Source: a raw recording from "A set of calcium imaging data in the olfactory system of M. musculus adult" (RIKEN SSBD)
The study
In vivo two-photon GCaMP imaging of the adult mouse olfactory system (sensory neuron cell bodies, their axon terminals in glomeruli, and mitral/tufted cells), comparing activity during nasal airflow (natural breathing, artificial sniffing or continuous flow) and during odors at several dilutions.

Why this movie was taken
It is one full-field odor trial among many. The mouse is living and tracheotomized, with artificial sniffing at one cycle per 0.6 s (inferred). GCaMP3 reports calcium in mitral/tufted cells, probably their dendrites in glomeruli (inferred). Odor: jasmone 1:100 (from the file name). Onset is not recorded; about 55 s is inferred from sampled trials of the series, and the end is unknown. Both panels show the same 509 x 509 µm field. Left: fluorescence, gray. Right: dF/F against the 48-53 s mean; black no change, red +30%, yellow +80%, white +150% or more, blue -25%, cyan -50%. 88 frames, 0.429 s apart, 39.9 to 77.3 s of an 81 s recording, 3-frame running mean, 4 µm blur. Detector offset, motion and bleaching are uncorrected. Single sniffs are not resolved; flicker or banding may be aliasing.

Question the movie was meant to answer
Does mitral/tufted cell fluorescence change around the presumed odor time, and if so where, in which direction and for how long?

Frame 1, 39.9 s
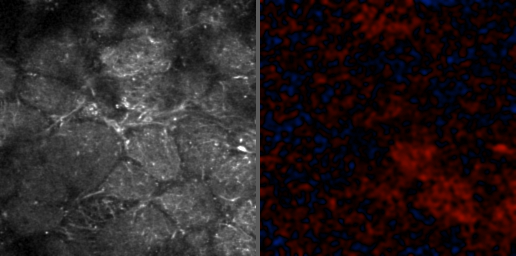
We are looking down on the glomerular layer of a living mouse's olfactory bulb. Each rounded, finely textured territory is probably one glomerulus, filled with the GCaMP3-labelled dendritic tufts of mitral and tufted cells. The darker seams likely hold unlabelled juxtaglomerular cells, glia and vessels, while the bright strands running between territories are probably labelled dendrites. From other work, sensory neurons expressing the same odorant receptor converge on each glomerulus and release glutamate onto these tufts. Local inhibitory neurons limit the response, so an odor can excite some glomeruli and suppress others. Nasal airflow alone can also drive the circuit: in anesthetized or awake rodents it activates sensory axons in about half of all glomeruli [PMC13116878]. The trial asks which glomeruli jasmone changes on top of that airflow-driven activity.

The odor is presumably still about 15 s away, so this is ongoing activity. Calcium is not uniform: a compact, angular glomerulus beside the junction of the bright strands, and a neighbouring cluster, sit only about 10% above their later 48–53 s reference, while most territories show noise-like scatter around it. That glomerulus-sized patchiness suggests shared fluctuation among tufts receiving common input, perhaps sniff-driven, though slow drift or aliased sniff rhythm could contribute. These glomeruli are therefore not silent before odor, and later changes must be judged against this wandering baseline.

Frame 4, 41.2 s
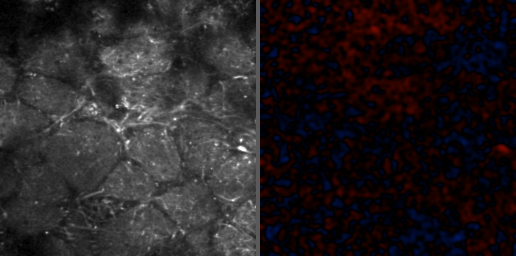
The mitral/tufted tufts that were elevated at the start let their calcium fall back to the reference level, within about a second and before any presumed odor. The compact glomerulus by the strand junction and its neighbouring cluster fade together: they are clearly weaker after one frame, patchy after two and indistinguishable from the surrounding scatter by 41.2 s. So we probably caught the tail of a brief, spontaneous or airflow-driven burst, with calcium being cleared and unbinding from GCaMP3. The three-frame averaging blurs the true decay rate. This makes the slow drift raised earlier an unlikely explanation for these glomeruli, though aliased sniffing remains possible unless the rise fails to recur.

Territories farther up stay weakly raised, and a few others dip slightly, close to noise. The small bright body near the edge, possibly a labelled cell soma, stays high, but its crescent-shaped signal could come from slight tissue movement rather than calcium.

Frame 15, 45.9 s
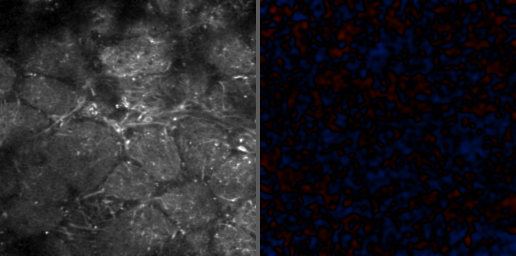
The mitral/tufted network is still idling, with weak, shared calcium fluctuations and no strong response in any glomerulus. From about 42.9 to 44.2 s, tufts in several territories sit slightly above reference. By 44.2 s the clearest patch fits the glomerulus just below the strand junction, and it is gone by 45.1 s, when much of the tissue is at or slightly below reference. This swing is barely above the scatter and weaker than the opening burst. If neural, it probably reflects airflow-driven or spontaneous input shared by tufts, but its breadth also allows aliased sniffing or slight focus shifts. Because a weak rise returned, aliasing cannot be dismissed, and the shallow dip is not evidence of inhibition.

The small bright body near the edge loses its elevated signal by 45.1 s. That could be a soma clearing calcium, but its outline also changes subtly, so tissue movement remains plausible. With odor still presumably about 9 s away, a jasmone response would have to exceed this restless baseline.

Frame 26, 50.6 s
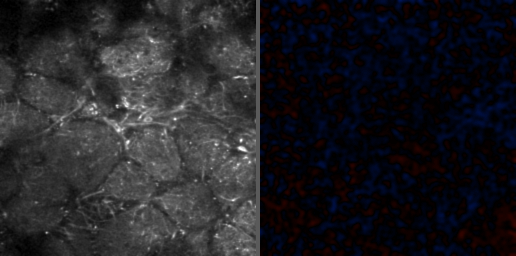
The mitral/tufted network is still at baseline, but its calcium fluctuations now follow individual glomeruli as well as broad regions. The glomerulus just below the strand junction, which is the angular one's lower neighbour, dips by about 4% at 46.8 s, sits slightly raised at 48.9 s and dips again by 49.8 s. A rounded glomerulus on the far side of the angular one's lower corner does nearly the reverse, rising about 5% at 47.2 s and falling just below reference at 48.9 s. The angular glomerulus itself moves less. Because these weak changes fill whole territories and differ between nearby glomeruli, uniform focus drift is a poor explanation; tufts within each glomerulus probably share receptor input and local inhibition.

The opposite swings need not mean mutual inhibition. Glomeruli driven at different phases of the sniff, sampled too slowly, could give the same alternation. The reference period began at 48 s, so offsets near zero are now partly built in. No glomerulus sustains a response.

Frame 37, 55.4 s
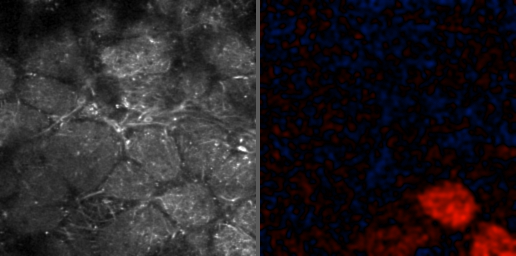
Two glomeruli abruptly switch from idling to excitation, probably because jasmone has reached sensory neurons whose receptors bind it. At 54.5 s their mitral/tufted tufts were indistinguishable from baseline. By 55.4 s, the rounded glomerulus that wandered upward at 47.2 s, and another at the nearby edge of the field, are roughly 20% brighter, also visible in raw fluorescence. A large territory beside them rises by only about 5%. Frame averaging blurs the exact onset, and all three lie where each scan ends, so the rest of the bulb may simply have been sampled too early.

The signal fills each territory and stops at its border, while the angular glomerulus stays at baseline, as expected if receptor-specific glutamate release drives all the tufts sharing a glomerulus. Tuft depolarization probably admits calcium through NMDA receptors and voltage-gated channels. Tissue movement would not brighten whole territories so selectively.

A weak rise of about 5% at 53.7 s, in the angular glomerulus's lower neighbour and in the rounded glomerulus, vanished by 54.5 s and resembles the earlier wandering. No convincing suppression appears yet; whether this response lasts remains to be seen.

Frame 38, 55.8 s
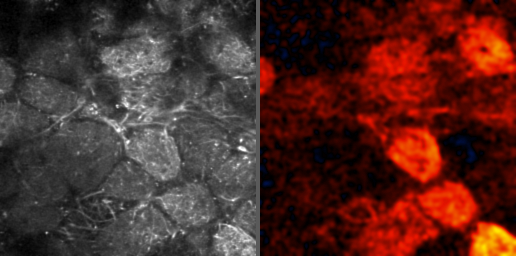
Excitation spreads from two glomeruli to a wider set within one frame, probably as jasmone-laden air recruits sensory neurons carrying several receptor types. The angular glomerulus, at baseline at 55.4 s, now rises about 35%, so its earlier quiet did not show that its receptors ignore jasmone. A glomerulus far across the strands rises similarly, as does the first responder, and the one at the edge of the field climbs to about 60%. The large territory beside the first responders and a pair beyond the strands rise more weakly, by 20–25%, as does a glomerulus cut off by the opposite edge of the field, while the broad territory next to the angular glomerulus barely changes. This graded pattern fits differing receptor affinities.

The apparent order is probably not biological: the first two are scanned last in each frame, so odor arriving partway through a scan would make them look early. In two repeat trials of this field the boundary between early and late glomeruli falls at other scan lines. Some strands and looping processes brighten too, suggesting calcium in dendrites as well as tufts. The small dip beside the angular glomerulus is too weak to call inhibition.

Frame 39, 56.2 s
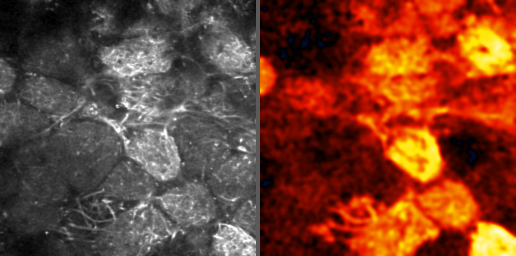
Jasmone-driven excitation is strong and selective, probably because receptor input has recruited mitral/tufted firing and dendritic calcium entry across the responding glomeruli. Tufts in the angular glomerulus and the one far across the strands double their signal, to about 75–80%, while the glomerulus at the edge of the field reaches about 100%. The large territory and the pair beyond the strands reach about 50–55%, and the glomerulus at the opposite edge about 45%. In the angular and across-strand glomeruli the last two increments are nearly equal, which is what three-frame averaging makes of one abrupt step, so the real onset was probably faster than this ramp. The first responder gains less and is overtaken by those two, so being early did not mean being strongest; it may be saturating or restrained by local inhibition.

The looping processes and strands now brighten clearly, consistent with spikes spreading calcium through dendrites outside the tufts. The broad territory and the one on the angular glomerulus's other side change little despite active neighbours, by about 10% and 5%, arguing against a field-wide artefact. That weak response probably reflects insensitive receptors, and the slight dip has not deepened into convincing suppression.

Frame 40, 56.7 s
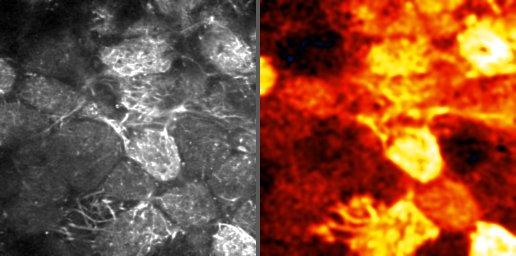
Jasmone-driven excitation has probably reached its working level in the fastest glomeruli while others are still climbing, so glomeruli differ in timing as well as strength. Mitral/tufted tufts reach about 100% in the angular glomerulus, about 120% in the one far across the strands, and about 130% at the edge of the field. A third increment after two similar ones completes what averaging makes of one abrupt step in the first two. The large territory and the pair beyond the strands climb to about 65–75%, and the glomerulus at the opposite edge to about 70%. Meanwhile the first responder slips from about 54% to 47%.

That slip makes the indicator saturation I suggested less likely, since saturation would give a plateau. Local periglomerular inhibition or fading receptor input could explain it, as could a different sniff phase sampled too slowly; one small step cannot decide.

Calcium rises further in the strands, from about 55% to nearly 90%, and in the looping processes, as expected if firing continues to invade the dendrites. The broad territory and the one on the angular glomerulus's other side remain only weakly raised, with scattered slight dips, so clear suppression is still missing.

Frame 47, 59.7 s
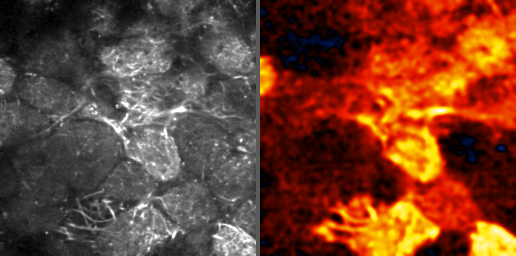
Jasmone-driven excitation peaks around 57.1 s and then relaxes at different rates in different glomeruli, so each circuit is adapting in its own way. Tufts in the glomerulus far across the strands fall from about 120% to 60%, and those in the upper one of the pair from about 73% to 35%. The angular glomerulus declines less, to about 67%, while the large territory with its looping processes barely fades and the strands stay bright. The glomerulus cut off by the opposite edge peaks slightly later, above 90%, and falls to about 60%. Receptor adaptation, presynaptic inhibition of sensory terminals and periglomerular inhibition could all contribute; in other work, adaptation differs between mitral/tufted glomeruli more than in their sensory input [PMC8474650]. Bleaching alone would not be so uneven. Odor may also be waning.

A small territory beside the strands, near the lower one of the pair, began rising with the others but keeps climbing, from about 45% at 57.1 s to 67%, as its neighbours fade. Slow recruitment or release from inhibition could explain this.

Weak dips of about 3% now appear in patches of the dim territory beyond the elongated glomerulus and of the one beside the angular glomerulus, although neither territory as a whole falls below reference. Modest lateral inhibition is possible, though low signal, uncorrected offset and drift limit that reading.

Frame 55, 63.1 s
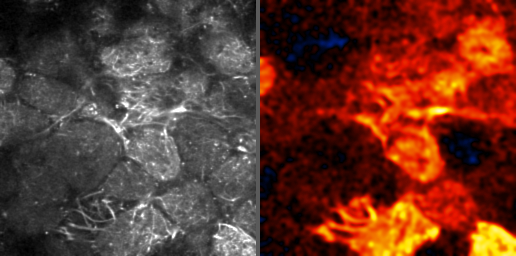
The mitral/tufted network has moved from fast relaxation to slow fading, with most responding glomeruli still held well above baseline. The opening burst cleared within about a second, so leftover calcium alone is unlikely to explain signals lasting several seconds. Tufts are probably still being driven, by continuing jasmone or odor lingering in the nose, against growing adaptation and inhibition.

The angular glomerulus slips from about 67% to 44%, losing a third of its signal throughout its area, perhaps because its receptors adapt fastest. The glomerulus far across the strands, the large territory, its looping processes and the edge glomerulus each lose only about a sixth. The first responder holds near 25–30%, so its early drop settled into a slow decline. The slow-rising territory stays active.

Dips of about 4% persist in patches of the same two territories, the one beside the angular glomerulus and, as a more continuous band, the dim one. This persistence strengthens the case for suppression of airflow-driven activity, although slow drift is not excluded.

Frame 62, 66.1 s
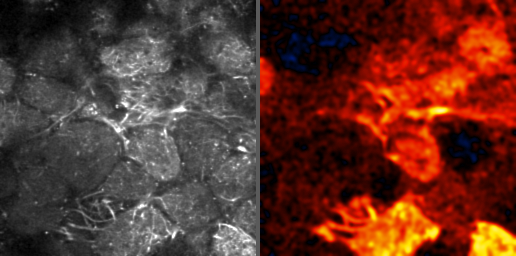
The responding glomeruli are separating into fading and persistent groups, probably because their receptor input and local inhibition change at different rates. Mitral/tufted tufts in the first responder fall from roughly 25% to 16% above reference between 64 and 66.1 s. The angular glomerulus slides steadily to about 32%, and the one far across the strands to about 40%. The large territory, its looping processes and the edge glomerulus barely change. A weak ripple about every 1.5 s rides on several of these signals, the period expected when a 0.6-s sniff is sampled at this frame rate, so part of the drive probably still follows each sniff.

Peak size does not predict persistence: the glomerulus across the strands peaked well above the large territory but now sits below it. Waning odor could drop weakly sensitive receptors first, yet receptor adaptation or presynaptic inhibition would give similar divergence. The strong remaining signals do not require odor to be off.

The dip beside the angular glomerulus persists without weakening as that neighbour fades, so if it is inhibition, other active glomeruli probably contribute; slow drift remains possible.

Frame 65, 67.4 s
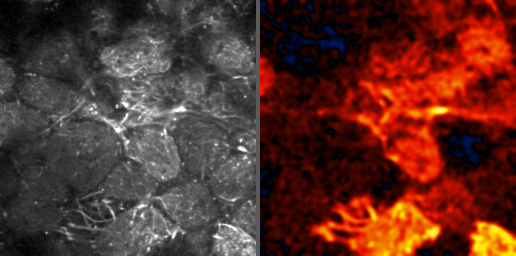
The mitral/tufted network keeps fading slowly, with no sudden drop to mark the odor's end. Tufts in the slow-rising territory beside the strands slip from about 47% to 41% above reference, and the glomerulus far across the strands weakens slightly. The large territory, its looping processes and the brightest stretch of strand hold nearly steady, so drive to those cells probably continues.

The angular glomerulus stays at about 31–36%, evenly across its area, as if all its tufts share the same fading drive.

The first responder stops falling and brightens faintly, to about 20%, from 67.0 s. The 1.5-s sniff-related ripple, easing inhibition or a passing change in airflow-driven input could explain this, but it is no larger than the pre-odor wandering.

Dips persist in the same two territories, slightly deeper beside the angular glomerulus, at about 5%. Sustained suppression remains plausible, but so does drift.

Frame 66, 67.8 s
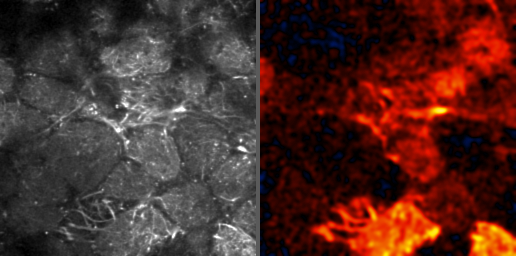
The responding glomeruli now lose calcium faster than in the preceding slow fade, so their jasmone drive is probably weakening or being inhibited more strongly. In one frame, mitral/tufted tufts in the angular glomerulus drop from about 31% to 19% above reference, and the lower one of the pair beyond the strands from about 32% to 20%. The glomerulus far across the strands falls from 36% to 27%, and the first responder loses its slight recovery, which therefore looks like ordinary wandering.

The edge glomerulus starts falling at the same moment, from about 68% to 53%, but has much further to go. The large territory with its looping processes loses only about a tenth to a fifth of its signal, and the slow-rising territory still less. Such unequal losses argue against a uniform focus or brightness change. Odor ending could unload some receptors sooner than others, but a shared sniff-related swing is also possible; frame averaging may hide a sharper step.

The dip beside the angular glomerulus shrinks as excitation falls, and the one in the dim territory shrinks a little. Easing lateral inhibition would fit, but the change is close to noise.

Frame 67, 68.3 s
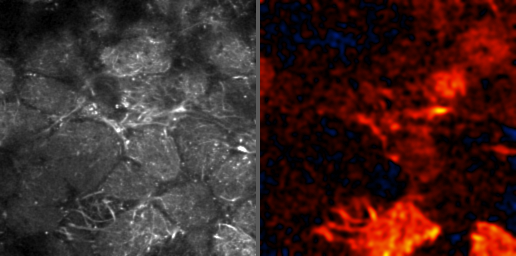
Jasmone drive is now clearly withdrawing from most glomeruli, as a second fast decrement follows the one at 67.8 s. Mitral/tufted tufts in the angular glomerulus fall to about 12% above reference, those in the glomerulus far across the strands to about 18%, and the first responder nears baseline. Frame averaging would spread one abrupt loss over several frames, so odor ending is a plausible cause, though stronger inhibition is not excluded.

The edge glomerulus loses a third of its remaining signal, from about 53% to 36%, and the large territory dims to about 37%. The slow-rising territory keeps a core near 35%, and one stretch of strand stays bright. Residual odor may still drive the receptors behind these persistent signals.

The dip beside the angular glomerulus has now gone as excitation falls, which supports the suggestion that lateral inhibition is easing; a faint dip instead starts in part of the angular glomerulus's lower neighbour. The small bright body near the field edge shows an adjacent rise and dip, so slight tissue movement may contribute there.

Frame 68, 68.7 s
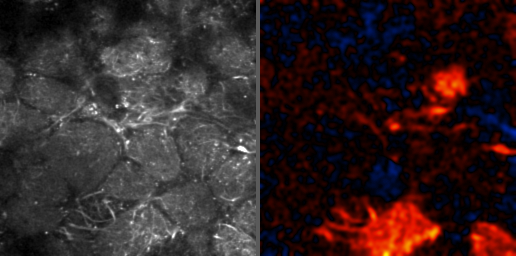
Mitral/tufted tufts in the angular glomerulus and the one far across the strands are now back at or near baseline, from about 10–20% above reference at 68.3 s, so their sustained excitation has essentially ended. The angular glomerulus lost its signal in three comparable decrements from 67.4 s, roughly as a three-frame average would render one abrupt drop. That favours a sudden loss of receptor drive, probably odor removal, over gradually strengthening inhibition, but does not prove it.

Other circuits outlast that drop. The slow-rising territory holds near 35%, while its neighbouring strand falls from about 50% to 35%, so that dendrite need not follow those tufts. The large territory with its processes stays near 33%. The edge glomerulus keeps falling, to about 22%, having begun its decline together with the angular one, so its longer response partly reflects a higher starting level.

Shallow dips now appear in the angular glomerulus's lower neighbour, in a territory beyond the pair and along the strand near the bright body. The territory beside the angular glomerulus, which dipped during the response, is no longer low. Post-odor suppression is possible, but drift, a focus change or a shared sniff-related swing could also contribute.

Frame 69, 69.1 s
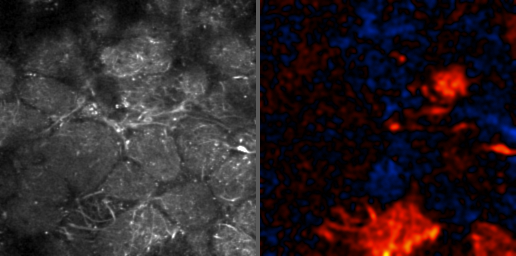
The network is passing from losing excitation to a slight undershoot, clearest in a glomerulus that barely responded to jasmone. The angular glomerulus's lower neighbour sinks to about 5% below its pre-odor level, while the angular glomerulus and the first responder are only about 2% below it. Lateral inhibition, or reduced airflow-driven input, could do this; in the responders, inhibition following their own firing is another possibility. However, each change is within or close to the pre-odor wandering, similar dips lie in the territory beyond the pair and along the strand near the bright body, and a shared sniff-related swing or slow drift could contribute. The territory beside the angular glomerulus, the dim territory and the opposite side of the field sit at or slightly above baseline, so dimming is not uniform.

The persistent circuits relax instead: the large territory and the slow-rising territory each lose a little signal, to about 27%, the edge glomerulus falls to about 15%, and the neighbouring strand to about 20%. Their slow decline probably reflects lingering odor or prolonged receptor firing rather than leftover GCaMP3-bound calcium alone.

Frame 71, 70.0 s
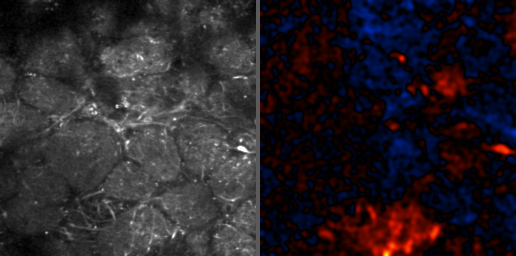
Jasmone-driven excitation is now leaving the persistent circuits too. The edge glomerulus, once the strongest responder, completes a continuous fall, from about 15% above reference at 69.1 s to baseline by 70.0 s. Tufts in the slow-rising territory halve to about 13%, the large territory drops to about 17% with its looping processes fading, and the neighbouring strand nearly returns to baseline. Baseline is thus reached over a second later at the edge than in the angular glomerulus, although both began falling together. The longer tail in the slow-rising and large territories probably reflects receptors of higher affinity that keep driving their tufts until residual odor falls below threshold, though differing inhibition or a shared sniff-related swing could contribute.

The undershoot has moved: the angular glomerulus now dips more clearly, about 4%, while the earlier dip in its lower neighbour weakens. That favours local post-excitatory suppression over steady drift there, but the change is small. The bright body keeps its signal beside a persistent dip, so movement could still explain it.

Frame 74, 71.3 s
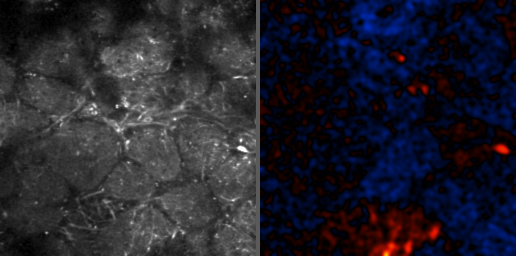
Jasmone-driven excitation has now nearly contracted to the large territory, while most of the surrounding network settles slightly below its pre-odor level. Tufts in the slow-rising territory finish their decline, sliding over about a second from 13% above reference into the scatter. The large territory loses signal more slowly, to about 9% on average, and its looping processes fade, but a core and a few bright spots remain well raised. Its receptors are probably still engaged by residual odor, since other tufts have already cleared their calcium.

The undershoot, roughly 5%, now fills the angular glomerulus and spreads into its lower neighbour, the first responder and the edge glomerulus. It stops where the glomerulus beside the angular one stays weakly raised, so territory-specific inhibition or reduced spontaneous firing after the odor is plausible. However, the far side of the field also loses its faint positive bias, which weakens my preference for local post-excitatory suppression: drift, bleaching or a shared sniff-related swing probably contributes.

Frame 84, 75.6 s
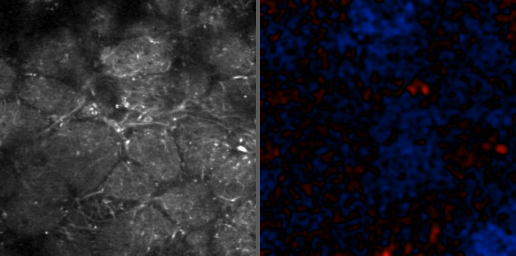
The last jasmone-driven circuit is now switching off. Mitral/tufted tufts in the large territory fade from about 9% above reference at 72.1 s to 5% at 74.7 s, then into the scatter by 75.6 s, leaving only a few raised spots at the edge of the field. Calcium held for seconds after other glomeruli fell silent suggests residual odor or prolonged receptor firing, with the final loss probably marking when that drive fell too low.

The undershoot becomes more local. The edge glomerulus, once the strongest responder, keeps a dip of about 9% that now fills a compact, rounded territory, while the first responder beside it returns to baseline. That contrast revives the case for glomerulus-specific post-excitatory suppression, since drift or bleaching should affect both. The angular glomerulus also stays about 5% low, as does the territory beyond the pair; the dim territory is only about 2% low.

The glomerulus beside the angular one brightens by about 2% as a whole between about 72.5 and 75.2 s and fades again, resembling pre-odor wandering.

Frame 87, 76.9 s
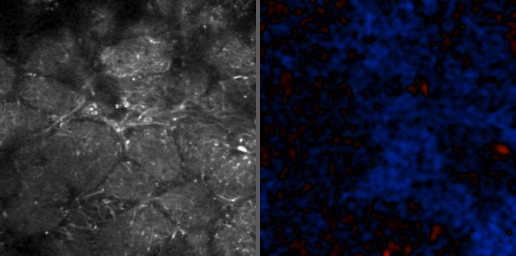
With jasmone-driven excitation over, mitral/tufted tufts settle slightly below their pre-odor level, and the dip widens rather than recovering. The angular glomerulus deepens from 5% to about 7% below reference after 76.0 s. Its lower neighbour drops to about 8% by 76.9 s, and the first responder to about 7%, while the edge glomerulus stays near 10% low. The first responder's return to baseline was therefore brief, so it no longer supports suppression confined to particular glomeruli.

The glomerulus beside the angular one stays near reference until 76.0 s, then also slips but dips less than its neighbours. Such territory borders still fit post-excitatory inhibition or reduced airflow-driven input. However, strands and territories that responded weakly dim too, so drift, bleaching, focus change or a shared sniff-related swing probably contributes.

The far side stays closer to reference. The bright body and a few spots around the formerly active large territory remain raised, but no whole glomerulus is clearly excited.

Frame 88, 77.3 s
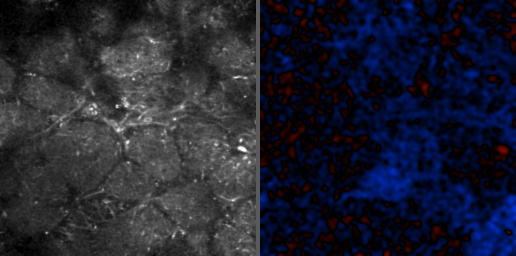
One glomerulus now sinks further while its neighbours barely change, so the late undershoot becomes more territory-specific again. Mitral/tufted tufts in the angular glomerulus's lower neighbour fall from about 8% to 11% below reference and the edge glomerulus reaches a similar level, whereas the angular glomerulus and the first responder hold near 7% and the far side sits nearer reference. Uniform bleaching or drift would not split neighbours this way, but one frame's step is no larger than the pre-odor wandering. The lower neighbour rose only about 20% during the odor, little more than the unresponsive territories around it, so its dip cannot simply follow its own excitation; lateral inhibition or a sniff-related swing is more likely.

Across the trial, several glomeruli were excited from about 55 s, peaked near 57 s and fell silent at different times between about 68 and 75 s, as expected if receptors differ in sensitivity to jasmone. Suppression remains plausible but unproven, and the recording segment ends before any clear recovery.

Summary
Sensory neurons sharing one receptor excite mitral/tufted tufts within one glomerulus, while local inhibition limits that drive. From 39.9 to 54.5 s the tufts fluctuated by no more than about 10%, probably with airflow or spontaneous input. At 55.4 s two glomeruli brightened, and by 55.8 s several had, including the angular one, the ones at two edges of the field and one across the strands. The apparent lead of the first two is probably scan timing. Most peaked near 57 s, some at 100–130%, then relaxed unevenly, with a weak 1.5-s ripple that fits the aliased sniff. The large territory with looping processes stayed strong, and a small territory by the strands started with the rest but peaked late, near 59.7 s. Signals fell together from 67.4 s. The angular and across-strand glomeruli reached baseline by 68.7 s, the edge one by 70.0 s, the slow-rising one by 71.3 s and the large territory by 75.6 s. Receptor affinity, adaptation and inhibition could explain these differences. Shallow dips of about 5–10% followed, in responders and in the angular glomerulus's weakly responding lower neighbour.

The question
Yes: mitral/tufted fluorescence rises clearly near the presumed odor time, in selected glomeruli and connected strands. The rise begins between 54.5 and 55.4 s, is unmistakable at 55.8 s, and lasts about 13 s in several glomeruli (gone by 68.7 s) and about 20 s in the large territory (75.6 s). The 66.1 and 69.1 s frames show how unequal the persistence is. Two repeat jasmone trials of this field reproduce the onset, the main responders and the order of decay. Decreases are only partly answered: weak local dips accompany the odor response, and a broader one remains at 77.3 s. Lateral shift stays below about 0.4 µm, but focus change, drift, bleaching and aliasing could contribute. The movie therefore answers clearly for excitation and partly for suppression. Without recorded odor timing or a blank trial, it cannot prove that jasmone is the cause.

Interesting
1. Response strength and persistence separate. The across-strand glomerulus peaks at about 120% and keeps a third of that at 66.1 s, whereas the large territory peaks at about 75% and keeps three quarters. Both repeats show the same, so the difference is fairly certain; its cause, receptor affinity, adaptation or presynaptic inhibition, is not. Image sensory terminals and tufts together across dilutions, with GABA-B receptors blocked.

2. A patch in the territory beside the angular glomerulus dips by about 3–5% during excitation and returns to baseline by 68.3 s, just as excitation withdraws; both repeats show this. The dim territory's dip is not reproduced. After the odor, the angular and edge glomeruli undershoot by about 5% and 10% in all three trials. Distinct lateral and post-excitatory inhibition is possible, with moderate confidence. Repeat trials with focus correction, offset subtraction, blank odor and local GABA block.

3. The angular glomerulus and the first responder shared the burst at 39.9 s but show no consistent coupling afterward or in the repeats. Instead, the angular glomerulus's lower neighbour and the territory beside the angular one fluctuate together before odor in all three trials (correlation about 0.6–0.8). They might share airflow sensitivity, sniff phase or intrabulbar coupling; confidence is low to moderate. Measure correlations over long recordings with faster imaging, with airflow on and off.

